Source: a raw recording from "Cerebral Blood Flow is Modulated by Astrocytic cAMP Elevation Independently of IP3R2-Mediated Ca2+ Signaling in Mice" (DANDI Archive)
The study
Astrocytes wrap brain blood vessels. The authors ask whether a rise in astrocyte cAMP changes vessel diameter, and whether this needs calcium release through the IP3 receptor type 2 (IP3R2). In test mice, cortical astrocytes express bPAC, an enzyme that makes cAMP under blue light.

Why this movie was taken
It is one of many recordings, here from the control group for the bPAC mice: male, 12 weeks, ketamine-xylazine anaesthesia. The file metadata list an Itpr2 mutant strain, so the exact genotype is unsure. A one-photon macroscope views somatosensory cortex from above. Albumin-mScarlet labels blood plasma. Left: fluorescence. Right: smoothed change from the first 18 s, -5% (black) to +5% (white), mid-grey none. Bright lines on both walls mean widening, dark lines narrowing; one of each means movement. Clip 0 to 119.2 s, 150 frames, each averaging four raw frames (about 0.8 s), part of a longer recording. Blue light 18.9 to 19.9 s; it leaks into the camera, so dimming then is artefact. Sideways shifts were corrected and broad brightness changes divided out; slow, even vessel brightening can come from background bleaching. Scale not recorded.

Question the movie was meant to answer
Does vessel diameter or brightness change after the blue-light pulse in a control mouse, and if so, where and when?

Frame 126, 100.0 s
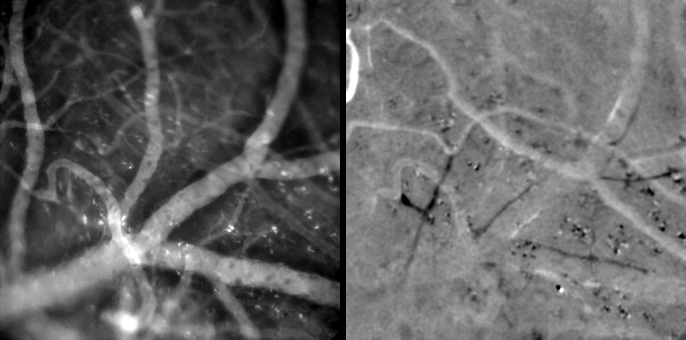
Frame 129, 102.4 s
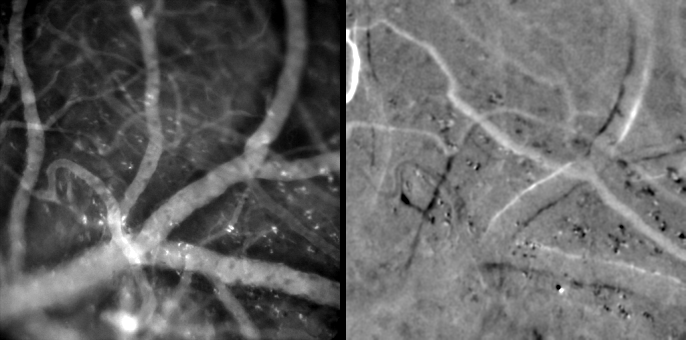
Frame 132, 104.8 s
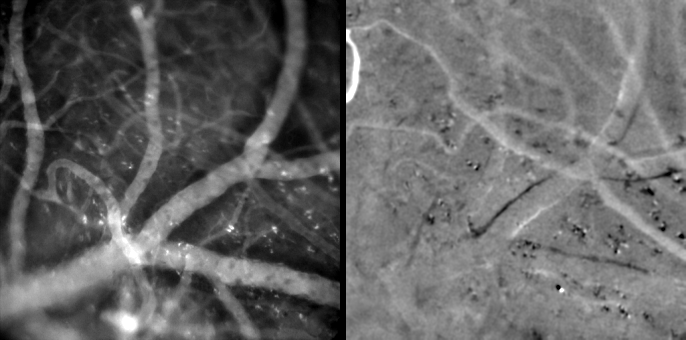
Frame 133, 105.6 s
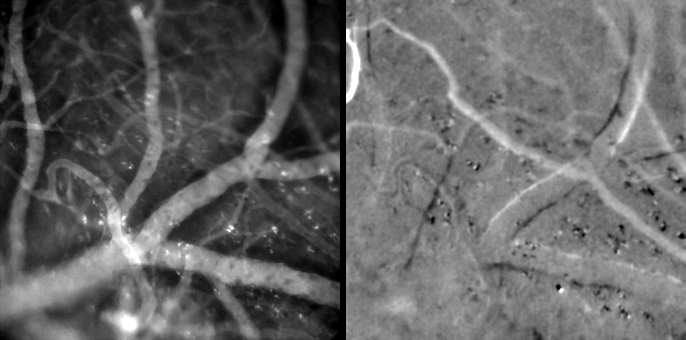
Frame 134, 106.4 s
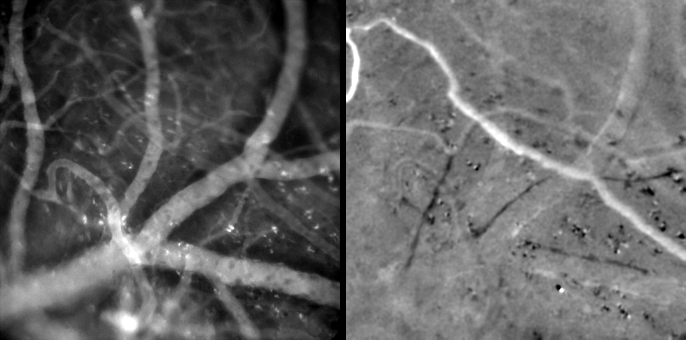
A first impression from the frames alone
Branches of one node hold opposite plasma signals for many seconds. Seen: from 98.4 s the vessel crossing the left-hand vein and, more variably, the arch are bright up to the meeting point, while the descending limb is dark below it. The limb recovers and darkens again at about 104, 110 and 113 s and weakens after 116.8 s, while the vessel crossing the left-hand vein stays bright. Earlier, at 47-54 s, the limb and arch were bright together, so this is a switch rather than a fixed difference. Known: red cells and plasma can split unequally at bifurcations. Inference: the split at this node, or tone at the mouth of the limb, changed at about 98 s. The same onset as the long vessel's step suggests a network-level redistribution of flow.

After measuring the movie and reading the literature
Dark blood enters a brain-surface vessel junction from below
At one junction of small vessels on a mouse brain, one branch turned dark three times while the other two stayed bright, and timing suggests that the darker blood came in through that branch and flowed on beside brighter blood, so the junction itself need not have changed how it divided blood.

Three small surface vessels appear to meet in this control mouse: an arch, a descending limb, and a vessel (W) that crosses the left-hand vein. The first reader saw the limb darken from 98.4 s while the others stayed bright and inferred a changed split of plasma and red cells at the node.

What could not be tested comes first. Depth, red cells, velocity and the 5 Hz raw frames are not available, so the connection of W, the hematocrit and the true delays remain unproven. Everything below rests on one node in one movie.

The observation holds. In 3 of 3 dark phases after 98 s the limb falls to about -2%, and in 2 of 2 recoveries it returns to about +0.3%, while W stays near +0.9 to +1.3%. The upper limb loses about 65% of its contrast at nearly constant width, but the lower limb narrows, so some constriction is possible. Shifts are below 0.1 px; a focus index correlates 0.35 with the limb after 98 s and 0.00 before. Two details change: W and the arch brighten gradually from about 75 s, and part of the arch darkens with the limb.

Timing argues against the limb as a starved daughter. The shared fluctuation comes first at the limb's base and later through the node and along the arch, about 0.11 s per 100 px, and this survives unfiltered values, flank subtraction, the left panel and removal of frame alternation. The delays are interpolated below the 0.8 s frame, and a rigid-motion control gave zero in only 3 of 6 pairs, so I give the inflow reading about 60%. In the arch, the darkening has one sign and lies to one side of the vessel, so movement does not explain it; the other side follows W clearly only within 40 px of the node. I infer neighbouring, poorly mixed streams. W's own direction could not be measured, and its opposition to the limb is weak before 98 s.

Averaging four frames, smoothing and division by broad brightness could blur delays and create opposite halos, but the contrast loss and the delay order are also in the left panel. That panel too is averaged, registered and brightness-divided; the raw file was not available.

Why the limb's blood changed is unknown. The long vessel rises in the same frame but follows only one of two recoveries. Blue light came 79 s earlier.

A strong antiphase pair occurs in 1 of 5 other movies; the rest were judged by eye, and an automatic screen failed. Opposed fluctuations of sister branches are known from cortical capillaries (PMC6750893). What may be new is the seconds-long, one-sided version in larger vessels. The source record does not mention it; the paper could not be opened.

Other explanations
First reader's version, a diverging node whose split switched at 98 s with the limb as a daughter: about 15%. For: W opposes the limb more strongly after 98 s. Against: the delay order and the arch's and its branch's matching darkening.
Constriction of the limb or of its feeding mouth: about 15%. For: the lower limb narrows 4.14 to 3.29 px and stays narrow (3.54 px) in recoveries, and blur could hide narrowing elsewhere. Against: upper limb loses about 65% of ridge height at nearly constant width.
W merely overlaps the other two at another depth: not exclusive of the above, perhaps 15-20%. Cannot be closed here; limb and arch share one continuous signal.
Movement, focus or processing: about 5%. Shifts are tiny; focus correlates 0.35 with the limb after 98 s, but a focus change should not darken one half of the arch with no opposite edge. Rolling shutter cannot give the order: far arch and mid limb lie at similar image heights yet differ by about 0.3 s.
Blue-light response: unsupported; the event is 79 s after the pulse and weaker dark episodes occur at about 8 s, before it.

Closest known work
Nearest: PMC6750893 (opened in passages): mouse cortical capillaries, in vivo and simulated; its Fig. 1E text describes daughter outflow velocities with negative correlation caused by alternating red-cell distribution. Same: opposed fluctuations in branches from red-cell traffic. Differs: velocity, not plasma brightness; diverging capillary nodes; that work focuses on time averages. Left as new here: held levels of several seconds in larger surface vessels, apparently arriving from the odd branch.
PMC4065105 (passages): in vitro, hematocrit profiles are skewed in branches after a bifurcation and may not regain symmetry before the next. Same: one-sided hematocrit. Differs: steady, in vitro, diverging.
PMC4735796 (passages): 2D simulation in which two streams enter a confluence and merge. Differs: simulation, streams soon develop into one.
PMC7571285 (passages): microfluidic network; imposed dilation redistributes hematocrit. Differs: imposed, in vitro.
PMC10487464 (passages): same label and method, diameters only.

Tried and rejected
Mean trace over the whole arch hid its one-sided change and was disturbed by the crossing with the long vessel. First side-vessel path was misplaced, corrected in a check. ICA panels of other movies were blank from scaling; seed maps used instead. Automatic antiphase screen failed its positive control: not used. W's flow direction: weak correlations, intervals touching zero. Limb against long vessel: high-pass r -0.14 to -0.18 before 96 s and about +0.1 after 98 s, so no network claim. Spatial high-pass in my traces leaves an opposite halo near the limb, which could mimic opposition; repeated with unfiltered values and flank subtraction. The loop vessel also varies opposite to the limb without a shown connection at the node; opposition alone is therefore weak evidence of a shared split.

